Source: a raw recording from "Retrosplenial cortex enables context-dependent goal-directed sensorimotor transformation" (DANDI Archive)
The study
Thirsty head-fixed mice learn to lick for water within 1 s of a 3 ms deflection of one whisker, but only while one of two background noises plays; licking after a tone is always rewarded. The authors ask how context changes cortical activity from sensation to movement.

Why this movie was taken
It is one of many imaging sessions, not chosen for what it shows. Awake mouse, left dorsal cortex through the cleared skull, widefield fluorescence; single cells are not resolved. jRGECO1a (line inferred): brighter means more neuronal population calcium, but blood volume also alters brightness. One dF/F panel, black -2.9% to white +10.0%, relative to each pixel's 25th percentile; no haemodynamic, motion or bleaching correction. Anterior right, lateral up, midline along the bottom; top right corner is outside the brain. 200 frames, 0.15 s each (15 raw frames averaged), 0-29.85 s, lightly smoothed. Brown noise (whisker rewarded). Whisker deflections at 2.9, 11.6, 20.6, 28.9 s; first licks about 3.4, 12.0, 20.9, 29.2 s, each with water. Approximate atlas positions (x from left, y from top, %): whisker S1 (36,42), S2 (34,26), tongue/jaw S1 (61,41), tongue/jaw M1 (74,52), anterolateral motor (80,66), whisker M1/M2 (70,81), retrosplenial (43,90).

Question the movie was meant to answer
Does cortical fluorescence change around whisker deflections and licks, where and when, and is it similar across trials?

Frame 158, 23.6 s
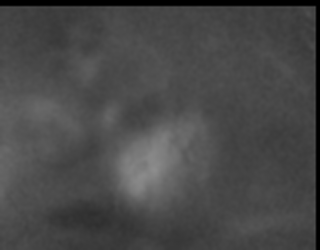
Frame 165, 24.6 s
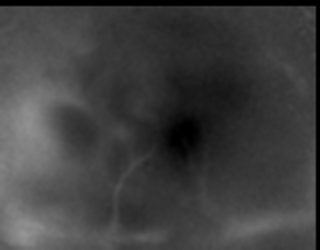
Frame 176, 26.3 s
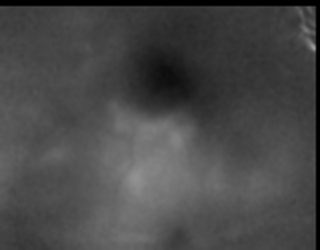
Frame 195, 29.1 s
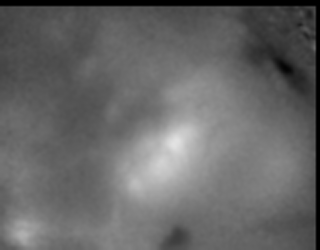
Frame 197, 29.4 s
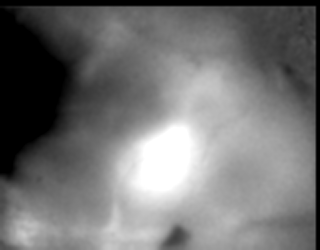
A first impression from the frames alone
A deep local dimming relocates across cortex in about 3.5 s between trials 3 and 4. Seen: at 24.6 s a compact dark spot lies on forelimb S1. By 25.5 s the darkness covers face and forelimb cortex. At 26.3-26.4 s only face cortex is dark. At 27.2 s face and frontal cortex are dark together. By 28.1 s that area has cleared and a rounded patch over posterior cortex is at the display floor. Cortex outside each patch stays near or above baseline. Established: cortical calcium carries infraslow and travelling fluctuations, and local sleep-like off periods have been reported in awake rodents. Inference: a pocket of reduced population activity may move or hop between modules. It would be unusually deep for an engaged animal, and deep dips imply tonic calcium at baseline. The notes report similar patches in two other jRGECO1a mice and not in the same form in two calcium-insensitive mice. With only two controls, an optical cause such as fluid, a paw or illumination stays open. The contact sheets cannot show whether the patch travels continuously or separate patches alternate.

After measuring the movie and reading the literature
Brief dark patches alternate between cortical areas
Between drinking bouts in one 30-second recording, face-and-forelimb cortex and then probably visual cortex of an awake mouse dimmed in separate flickers rather than as one travelling patch; local dips of this kind appeared in four of four calcium-indicator recordings (three mice) and in neither of two calcium-insensitive ones.

Said first: the tests that would settle cause (simultaneous reflectance, spikes, body video, unclipped 100 Hz data) could not be run, and counts do not support a fixed order of areas.

About 3.5 s after the third licking bout a dark spot opens near forelimb sensory cortex, spreads over face and anterolateral cortex, and by 28 s a dark patch lies over posterior, probably visual, cortex. The first reader saw these frames correctly. With every frame, it does not look like one object moving. The anterior patch is floor-deep for about 1 s, small at 26.1-26.4 s, below the size cut at 26.7-26.85 s, and back at 27.15 s over 16 mm2. At 27.45 s face and medial posterior patches are dark together. While sensorimotor cortex is dark, the visual region is 2-3% above baseline; it dips after sensorimotor cortex recovers. In this episode areas replace one another. Within posterior cortex there is a short medial-to-lateral shift.

Such dips are common. Tongue/jaw S1 crosses -1.4% seven times and visual nine times in 30 s. Interior local dips occur in 4 of 4 jRGECO1a movies from three mice (41-86 of 200 frames) and 0 of 2 tdTomato movies. That test was chosen after a simpler count failed to separate the controls. tdTomato dims deeply too, but from the skull edge during licks.

Alternation is not a general rule: plain correlations between the two regions run from -0.07 to 0.65, and in PB189 both are once dark together. Only 3 of 9 licking bouts are followed by a clear anterior dip, and 12 of 32 posterior onsets follow an anterior one.

Could processing have made it? Averaging 15 raw frames hides motion faster than 0.15 s and can alias rhythms above 3.3 Hz. The display floor flattens depth and outline. Subtracting each pixel's 25th percentile sets what counts as a dip, but a fixed offset per pixel cannot make a region fall and recover in time. The excerpt is 30 s, so rates for the session are unknown. No haemodynamic correction was applied, and vessels brighten during the episode; a slow blood part is likely, though 3-4% drops in one frame are too fast for it (established knowledge).

The best account is area-scale falls in population calcium signal between bouts. Whether neurons fall silent or areas lose movement-related drive is untested. The source passages do not mention it. The nearest paper opened, PMC10592480, reports strong resting fluctuations in these same regions with haemodynamic correction. What is left is a single-trial example during a task, with its order seen once.

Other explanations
1) One travelling pocket: about 7%. Against: flicker, no patch at 179-180, coexistence at 184. For: short medial-to-lateral shift inside posterior cortex; lagged S1-to-visual correlation 0.42 at 2.7 s above a shift null, discounted because the lag was the maximum chosen, it ranges 0.45-3.15 s between movies, and one tdTomato movie passes the same null. Motion completed within one 0.15 s averaged frame cannot be excluded.
2) Haemodynamic dimming after licking (563 nm excitation, no correction found): about 12% as main cause, likely contributor to the slow trend. For: 3 of 9 jRGECO1a bouts with follow-up have a 1-s tongue/jaw S1 mean at or below -1% within 2-6 s of the first lick (main 20.9 s: -2.3%; PB174 3.3 s: -3.0%, 12.0 s: -1.4%); most tongue/jaw S1 power lies below 0.5 Hz in every movie (0.78-0.89). Against: 6 of 9 bouts lack it; PB189 shows a dip after a no-lick trial; one-frame swings are too fast for blood volume (established knowledge); none in the tdTomato interior. The tdTomato sample contains only 2 licking bouts (PB198), none in PB195.
3) Paw, fluid, illumination or motion: about 5%. In tdTomato these give floor-deep dark areas along the anterolateral skull edge with sharp vessels; the target patches lie inside cortex. No camera view was available to exclude a paw.
4) Loss of movement-related drive area by area rather than an internal off state: about 30-40%, inside the broader calcium account.
5) Noise or clipping as the cause: under 1%; clipping does flatten depth and outline.

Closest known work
NEAREST: PMC10592480 (opened by passages). Same: widefield jRGECO1a, awake head-fixed mice, strongly fluctuating activity during quiet rest, strongest in anterolateral frontal, lateral somatosensory and visual cortices, haemodynamically corrected; offers thalamocortical or slow-wave-like activity as a possible source. Differs: spontaneous behaviour on a wheel, correlation states; passages read do not isolate local dimming patches. Left as new: a single-trial example between rewarded bouts of a licking task, with deep dips in sensorimotor then posterior cortex, order seen once.
PMC7758730 (opened by passages): 3-6 Hz widefield calcium fluctuations in task mice, mostly global, largest change in somatomotor cortex, reduced for seconds after reward. Differs: global, faster than this movie resolves; its post-reward result speaks against simple post-reward drowsiness.
PMC8285666 (opened by passages): whisker-evoked orofacial deactivation confirmed in spiking, and a negative intrinsic signal in visual cortex of tdTomato mice about 1 s after a visual stimulus (supports a possible haemodynamic part). Differs: stimulus-locked, averaged.
PMC5648115 (opened by passages): anterior-posterior anticorrelation and propagation of 0.4-4 Hz calcium under anaesthesia, not seen awake.
PMC6476345 (opened by passages): alternating populations within synchronised states in rat laminar recordings; not spatially comparable.
PMC12632314 (abstract only): optogenetically induced local ON/OFF periods in awake mice.

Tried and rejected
Results against the reading or uninformative: (a) the first 'compact patch' count did not separate controls (jRGECO1a 73, 23, 38, 54; tdTomato 34, 43 frames), because edge shading passes it; the interior difference-of-Gaussians test (41-86 against 0) was chosen after this failure and not tested on a fresh movie. (b) An earlier transient-dip count separated only in degree (jRGECO1a 59, 45, 58, 48; tdTomato 27, 10 frames). (c) tongue/jaw S1-visual correlation is not consistently negative: raw -0.07, 0.65, 0.46, 0.19; high-passed 0.21, 0.50, 0.21, -0.01 (main, second PB177, PB189, PB174), so 'alternation' describes episodes, not a general rule; global regression gave -0.63, -0.04, -0.13, -0.52 but also -0.93 and -0.67 in tdTomato and was rejected. In PB189 at about 28-29.5 s both regions are dark together. (d) Lagged correlation rejected. (e) Tongue/jaw S1 dip-map overlap unstable, IoU 0.10-0.76. (f) A post-lick rule: 3 of 9 bouts, not supported as a rule. (g) tdTomato tongue/jaw S1 did cross -1.4% four times in PB198, to -3.2%, during licking, as a spread from the skull edge: an anterior ROI value alone cannot identify calcium.

